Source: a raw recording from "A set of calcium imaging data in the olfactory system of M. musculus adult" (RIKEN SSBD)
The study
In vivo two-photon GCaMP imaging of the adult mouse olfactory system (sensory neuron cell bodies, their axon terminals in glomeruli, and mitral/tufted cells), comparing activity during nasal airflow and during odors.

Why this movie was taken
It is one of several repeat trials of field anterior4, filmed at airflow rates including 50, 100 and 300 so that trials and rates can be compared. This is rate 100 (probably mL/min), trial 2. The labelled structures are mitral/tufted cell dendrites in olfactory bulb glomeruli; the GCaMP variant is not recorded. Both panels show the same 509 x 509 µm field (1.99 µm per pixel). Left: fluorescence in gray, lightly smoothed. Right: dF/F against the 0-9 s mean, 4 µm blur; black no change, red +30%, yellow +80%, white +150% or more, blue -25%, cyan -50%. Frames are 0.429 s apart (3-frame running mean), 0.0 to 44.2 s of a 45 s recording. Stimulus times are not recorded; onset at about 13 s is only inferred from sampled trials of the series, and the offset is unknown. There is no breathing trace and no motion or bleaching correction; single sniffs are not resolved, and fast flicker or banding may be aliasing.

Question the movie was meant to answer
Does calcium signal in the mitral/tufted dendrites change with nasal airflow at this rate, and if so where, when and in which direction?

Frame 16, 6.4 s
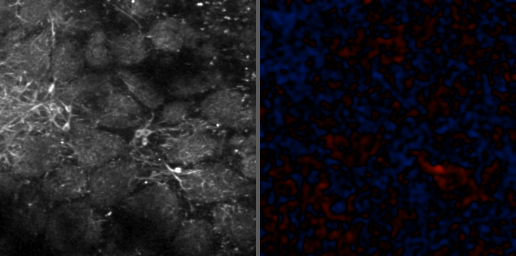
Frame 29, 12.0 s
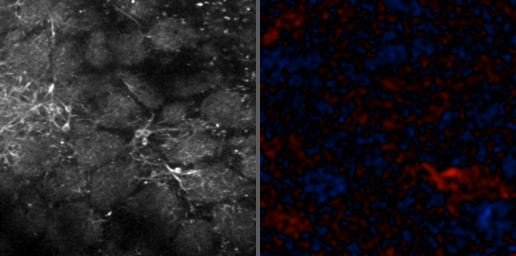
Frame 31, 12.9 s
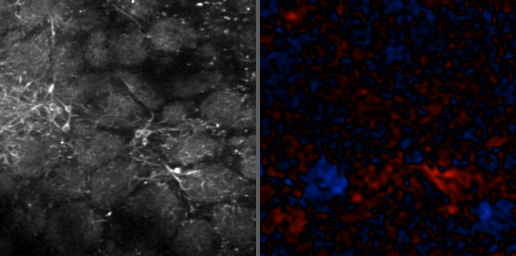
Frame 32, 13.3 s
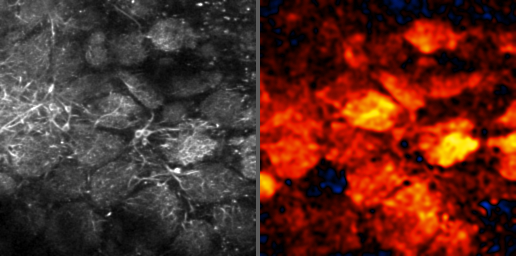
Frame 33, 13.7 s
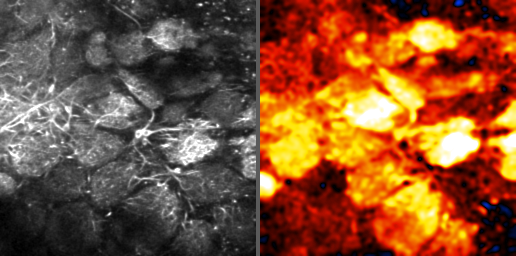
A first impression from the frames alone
A single cell in the recruited central cluster seems to sit out the airflow volley, although it is active before and after it. Seen: a compact round spot of cell-body size rises at 3.4-4.7 s and is low at 8.6 s. At 13.3-16.3 s a spot at the same position stays near or below its mean, while neighbouring somata and tufts approach the display limit. A spot there is raised again from about 18-20 s, clearly at 22.3-22.7 s and 27.5 s. The notes treat the central somata as recruited together and do not mention this exception. Because the spot rises at other times, it is not simply an unlabelled hole. Inference: this cell may belong to another glomerulus, or be a differently wired juxtaglomerular cell that is inhibited at onset and released later. That would be cell-by-cell opposition within tens of micrometres.

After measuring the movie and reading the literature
One neuron skips the airflow volley, rises after
In a mouse's smell centre, one small nerve cell shows no neighbour-like calcium rise when airflow strongly excites the cells beside it, and in six of six recordings it is more active just afterwards; whether it is actively silenced is not proven.

What is not shown comes first. Active silencing of this cell is untested: there is no electrical recording, no trial without airflow, and only one readable trial at rate 300. The one test I could run, whether its raw brightness falls below its own usual range during the volley, came out against it in five of six movies.

What is seen is narrower and solid. When airflow starts, two cell bodies in the central cluster at least double in brightness. A third small cell body just below shows no such rise in six of six movies, at three flow rates and two depths; the largest change is +11%, in 100_3. It is not a hole or a dead cell. It shows transients before and after, and its fluctuations are shared by a thin dendrite leaving down and left. With the dendrite outlined on later frames and tested on pre-stimulus frames, the correlation was 0.47-0.79, above the 95th percentile of displaced outlines in all six movies, though only just in 300_3, and above all of them in four.

After the volley the cell is more active than during it in six of six movies. Leaving out the movie in which I chose the cell, the combined circular-shift p is 9e-5. Single movies are weaker (0.010 to 0.26), and 100_4 is marginal. Its rise comes between 0.9 s before and 3.0 s after the neighbours' response has ended.

At rate 300 the neighbours stay active for about ten seconds, the cell stays below its earlier mean for 9.4 s, and it rises as they stop. Its raw signal falls from 89 to 79 although scattered light is rising. This favours inhibition, but it is one movie, and similarly long low stretches occur in 50_1 and 100_4 without being tied to airflow. Background subtraction gives larger falls, but it also makes a fixed speck fall, so I do not count it. I put inhibition at about 55%; an off response without inhibition is the main rival.

Smoothing could hide a very brief response or a small fall, but not a multi-second rise. Movement is sub-pixel.

The nearest paper I opened, PMC3578271, recorded mouse juxtaglomerular neurons that are active at rest, silenced by odor and, in 4 of 7, rebound. PMC6597857 imaged tufted cells suppressed by inhaling clean air. What is left as new is one airflow-driven example in one field. The probable source paper could not be opened. The target glomerulus, cell type and mechanism remain unknown.

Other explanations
1. Off or delayed excitation without inhibition: fits the flat raw trace in five short volleys and the rebound in 6/6; the fall in 300_3 is against it. About 25-30%.
2. Not driven at all, later transients coincidental: against it, 6/6 direction and p 9e-5 without the ROI-defining movie; for it, four of six single-movie p values are between 0.048 and 0.26 and the cell fluctuates spontaneously. About 12-15%.
3. Shift or focus change of a bright neighbour: same position before and after, sub-pixel movement, a separate dendrite with the same time course. 100_2 changes focus after about 30 s, which lies outside the finding's frames. About 2%.
4. Vessel, dead or autofluorescent body: against it, transients and a co-active dendrite. Under 2%. Some other holes in the onset dF/F map are fixed bright puncta, so a hole alone is not evidence.
5. Tufted cell versus inhibitory interneuron: cannot be separated; the mitral/tufted labelling stated in the record favours tufted.

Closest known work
Nearest: PMC3578271 (opened, passages). In vivo mouse juxtaglomerular neurons: 12% of odor-responding cells INHIBITED, 3% OFF; 7/7 recorded inhibited cells were continuously active and fell in firing (median 88%); 4/7 showed rebound. Same: ongoing activity, pause or off response, variable rebound. Different: odor, electrical proof of inhibition, many cells.
PMC6597857 (opened, passages): superficial tufted cells (21/231) and mitral cells (2/89) phasically suppressed by inhaling clean air. Same: air alone, GCaMP. Different: per-inhalation, no multi-second rebound in the passages read.
PMC5890244 (opened, passages): sister mitral/tufted cells with excitatory or inhibitory odor responses.
PMC6620393 (opened, passages): vasopressin superficial tufted cells mainly inhibited by nerve stimulation, rat slice.
PMC13116878 (opened, passages): airflow affects basal glomerular activity.
PMC3027679, PMC5179112 (not opened).
Left as new: only this single airflow-driven example of non-recruitment with a multi-second after-rise repeating in six trials.

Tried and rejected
Against the reading: neuropil subtraction as proof of inhibition was rejected, because the same fit makes a static punctum fall (108 to 52, 94 to 67, 59 to 19 in the three same-plane movies). Raw volley level against same-length pre-stimulus windows: not unusual in 5/6. 100_3 rises during the volley; 100_4 rebound p 0.26; in 100_2 the rise comes 3.0 s after the neighbours' end. Earlier 'outside baseline' wording for the short volleys was dropped.
The blind scan in the three same-plane movies gave three patches of 8 px or more. Followed up, (83,167) is excited during the volley in 6/6, so not the same pattern; (59,237) is flat in the volley with a small later rise. So this cell is not a count of a population. A second cell at (178,169) is inconsistent and near saturation.
Projection, averaging or excerpting: the 3-frame running mean (about 1.3 s) can blur onsets and hide a brief early response, but it cannot remove a 3-10 s rise. Spatial smoothing and out-of-focus light add signal from bright neighbours and would hide a fall, not make one. Gamma and 8-bit display values were linearised only approximately, and the detector offset is unknown, so percentages are approximate. All 104 frames per movie were used.

